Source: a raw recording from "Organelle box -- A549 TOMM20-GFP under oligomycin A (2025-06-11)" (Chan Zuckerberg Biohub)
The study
Live, uninfected A549 human lung adenocarcinoma cells, with TOMM20 tagged with GFP at its own gene, were given oligomycin A (0.5 or 5 uM), which blocks mitochondrial ATP synthase, or the vehicle DMSO. Filming began about 3 h or about 21 h after treatment; nine fields were filmed per condition.

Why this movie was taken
It is one field of many, from well 05, given oligomycin A 0.5 uM 3 h before the first frame; nobody chose it for what it shows. Other wells include DMSO at the same time. Top left: TOMM20-GFP, marking the mitochondrial outer membrane. Top right: brightfield, one plane. Bottom left: nuclear stain. Bottom right: merge, GFP green and nuclei magenta. Spinning-disk confocal; only 3 frames, at 3, 4 and 5 h after treatment; 0.349 µm per pixel. GFP is a maximum projection that may not span the cells' whole depth. Fluorescence is reduced in size and shown with gamma 0.7 at fixed contrast; the brightest parts can saturate. Bleaching, drift and focus are not corrected. Cells can move, divide or detach unseen between frames. There is no frame from before treatment.

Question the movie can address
What do the mitochondria, nuclei and cell outlines look like between 3 and 5 h after 0.5 uM oligomycin A, and does anything change?

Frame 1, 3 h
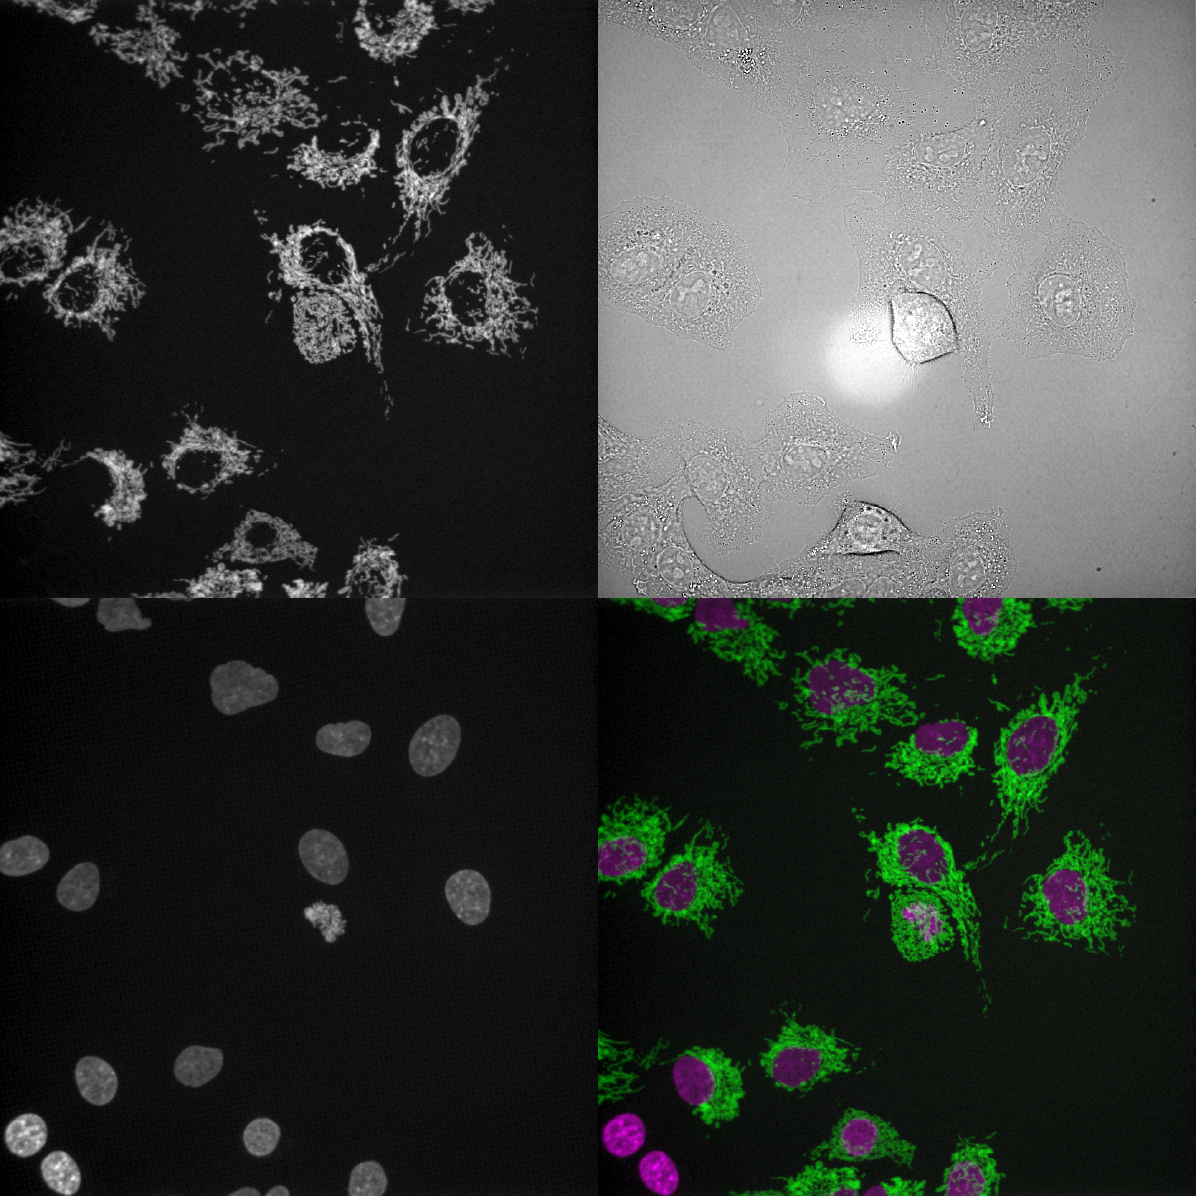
These A549 cells carry TOMM20, a receptor of the outer-membrane protein import complex, tagged with GFP, so the signal traces mitochondrial shape but not membrane potential or ATP output. Normally, respiration pumps protons out of the matrix and ATP synthase uses their return to make ATP, while fusion and fission continually remodel the tubules. Oligomycin A blocks the synthase's proton path. In fibroblasts this slows respiration and keeps membrane potential high (PMC11089353); cells are expected to lean more on glycolysis, and in some, stress-activated OMA1 may cleave OPA1, limiting fusion.

At 3 h, most cells still keep their mitochondria as threads and short tubules, dense around the nucleus and sparser toward the spread edges, rather than collapsed into swollen spheres. A DMSO field at the same time also holds mainly threads with some short pieces, so no drug effect on shape is evident yet. Interphase nuclei are mostly smooth ovals, and most cells remain flat and attached. One thickened, still angular cell has condensed, irregular chromatin among dispersed mitochondria, probably prometaphase, so it apparently still had enough energy to enter mitosis. A second cell, near the bottom, also stands thicker than its neighbours but has an ordinary interphase nucleus. Two neighbouring cells with brighter nuclei show almost no TOMM20-GFP; they probably lack the tagged protein, since their intact nuclei and outlines argue against mitochondrial loss through death.

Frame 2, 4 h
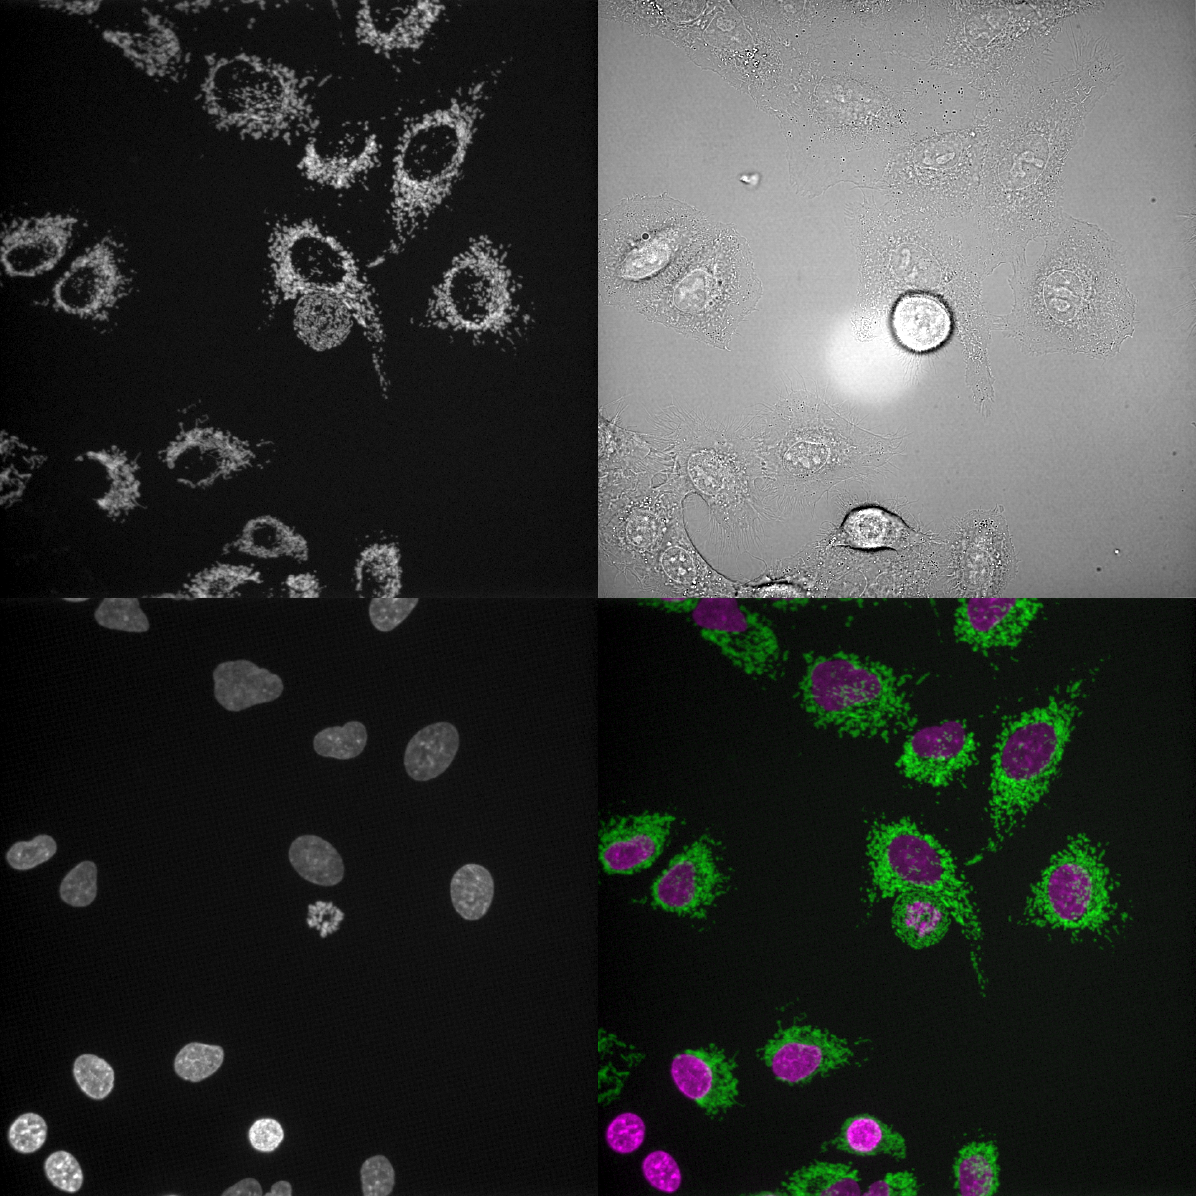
Two kinds of change have begun. In the central, right and upper cells the mitochondria are breaking up: threads that ran outward at 3 h are mostly short rods and dots by 4 h, although these cells stay spread. Around the lower left the cell body fails first: three cells have withdrawn their thin edges, leaving fringes of retraction fibres, while some of their mitochondria are still threads. Lost adhesion or raised contractility could cause this. The left pair also draws in its mitochondria, and one of the two has thickened.

Fission probably now outpaces fusion in the spread cells. Blocked ATP synthase could activate OMA1 to cleave OPA1, or AMPK to promote DRP1-driven fission, but neither is measured, and mitochondria also shorten by this time in a DMSO field, so oligomycin is not needed for such a change. Stress from imaging the dye-loaded cells or from recent handling is a fair alternative.

The nuclear stain roughly doubles in two of the retracting cells and triples in the thick cell near the bottom, which has contracted further. Their nuclear areas fall by less than a fifth, so shrinkage cannot explain it; more dye probably entered or bound. Most other nuclei brighten little.

The mitotic cell has rounded fully, with its chromosomes in a ring, either a prometaphase rosette or a metaphase plate seen end-on. It shows no anaphase an hour later, a possible delay.

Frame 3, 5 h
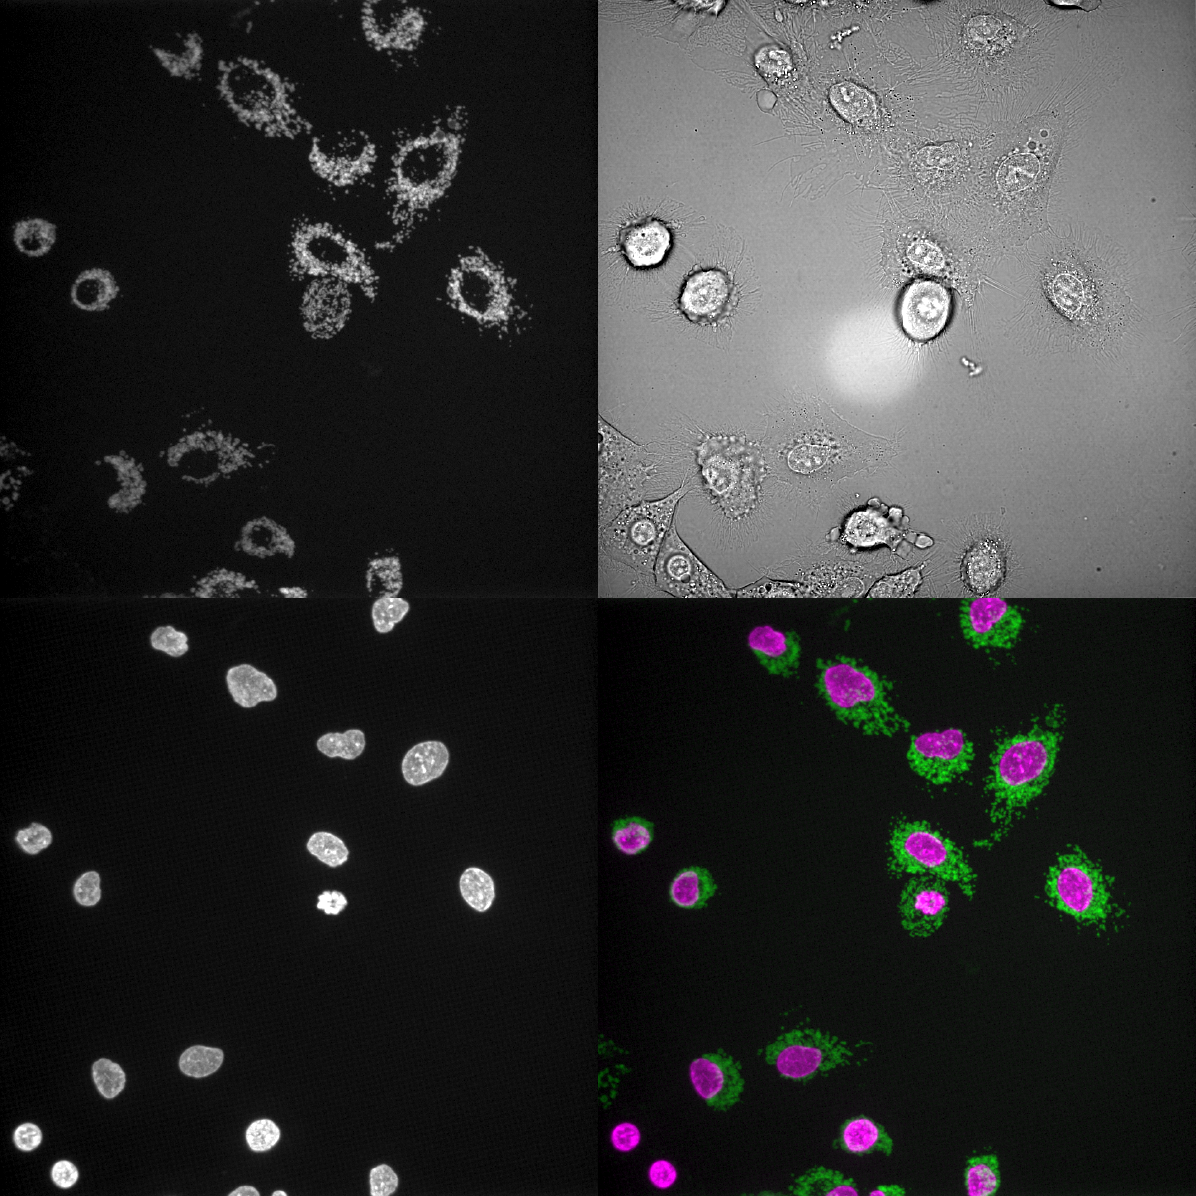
Retraction now spreads to most of the field, and cells are failing as whole cells. The pair at the left has rounded up, leaving fine retraction fibres where the cells had spread, and their mitochondria have gathered into tight perinuclear rings. Fibres now also fringe the upper and right cells, and the central cell has lost its long process. The contracted cell near the bottom blebs around an interphase-like nucleus, which favours injury over mitotic entry. Blebs form when actomyosin contraction detaches membrane from the cortex. Its nucleus is unfragmented, so apoptosis is not established.

Most nuclei, including those of the two GFP-negative cells, lose roughly a quarter to a half of their area in this hour. In the upper, central and right cells the stain brightens about three-fold, and its total rises too, so condensation alone is not enough and more dye probably entered or bound; the lower-left nuclei, already bright, change little. Vacuoles appear in several cells, including the GFP-negative pair.

Mitochondria are now mostly dots, and in the lower-left cells many are rounded and wider than the former threads, which suggests swelling. Dimmer TOMM20-GFP could reflect bleaching or mitochondria leaving the imaged depth as cells round.

The mitotic cell's chromosomes have drawn into a tighter, brighter clump without anaphase, supporting arrest. ATP shortage could contribute, but a DMSO field at the same time also shows fibres, rounding, blebs and small bright nuclei. Oligomycin is therefore not required for this injury; stress from light on dye-loaded cells or from recent handling is a stronger candidate.

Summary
TOMM20-GFP reports the shape of the mitochondrial outer membrane, which depends on the balance of fusion and fission. Oligomycin A blocks ATP synthase, which should leave these A549 cells more dependent on glycolysis; neither ATP nor membrane potential was measured. At 3 h most cells were spread and kept threads and short tubules around smooth nuclei, and one cell was probably in prometaphase. By 4 h mitochondria in the central, right and upper cells were mainly rods and dots while those cells stayed spread; three lower-left cells had instead already withdrawn their edges, with some threads left. Nuclear stain had risen sharply in two of these and in a contracting cell near the bottom. By 5 h most cells had retracted, leaving fibres; the left pair had rounded up, the bottom cell was blebbing, and some lower-left mitochondria looked swollen. Most nuclei were smaller and brighter. Total stain roughly doubled in a typical nucleus between 3 and 5 h, so besides condensation, more dye probably entered or bound. The mitotic cell showed no anaphase. Fragmentation and retraction therefore came in different orders in different cells.

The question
The movie answers the descriptive question clearly for this field: mitochondria shorten from 3 h on, edge retraction starts at the lower left by 4 h and becomes general by 5 h, and nuclei shrink mostly between 4 and 5 h. It does not show an oligomycin effect. A DMSO field filmed at the same times also goes from threads to fragments, then retracts, rounds and blebs, with nuclei losing about a quarter of their area and brightening nearly three-fold. A DMSO field filmed from 21 h stayed spread with nearly unchanged nuclei, whereas a 0.5 uM oligomycin field from 21 h was injured by its last frame. Imaging alone thus does not always cause this injury; recent handling together with light on dye-loaded cells could explain the early wells, and the drug might add sensitivity. One field per condition cannot settle that. Defocus does not explain the fibres, rounding or blebs. Hourly frames cannot show individual fission events or prove death; dimmer TOMM20-GFP may be partly bleaching.

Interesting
1. In the central cell mitochondria broke up in place before the cytoplasm retracted: its long process still held them, as fragments, at 4 h and had withdrawn by 5 h. Lower-left cells did the reverse, losing their edges while some threads remained. Neither event therefore seems to need the other, and both may follow a shared stress. I am fairly confident of the two orders but not the mechanism. Faster imaging with OPA1 blots and OMA1 or DRP1 knockdown, in DMSO and drug wells, would test it.

2. The two GFP-negative cells shrank their nuclei by roughly a third in diameter while still attached and angular. Nuclear shrinkage thus needs neither GFP nor full rounding, and may reflect ion and water loss or dye-related damage. The shrinkage is clear; its cause is uncertain. In other cells at 4 h the stain rose before much shrinkage, which suggests that dye entry or binding changes first. Comparing dye-free, low-light and unfilmed wells, with volume, membrane-integrity and caspase reporters, would separate these.

3. The mitotic cell's chromosomes went from an irregular mass through a ring to a tight clump of about half the area, over at least 2 h without anaphase. A metaphase cell in the later DMSO field divided within an hour. This could mean checkpoint arrest or dying chromatin; strong illumination alone prolongs mitosis in other human cells (PMC10620154). I am moderately sure of the delay. Tubulin and cyclin B1 reporters, with and without checkpoint inhibition, would distinguish them across many mitoses.

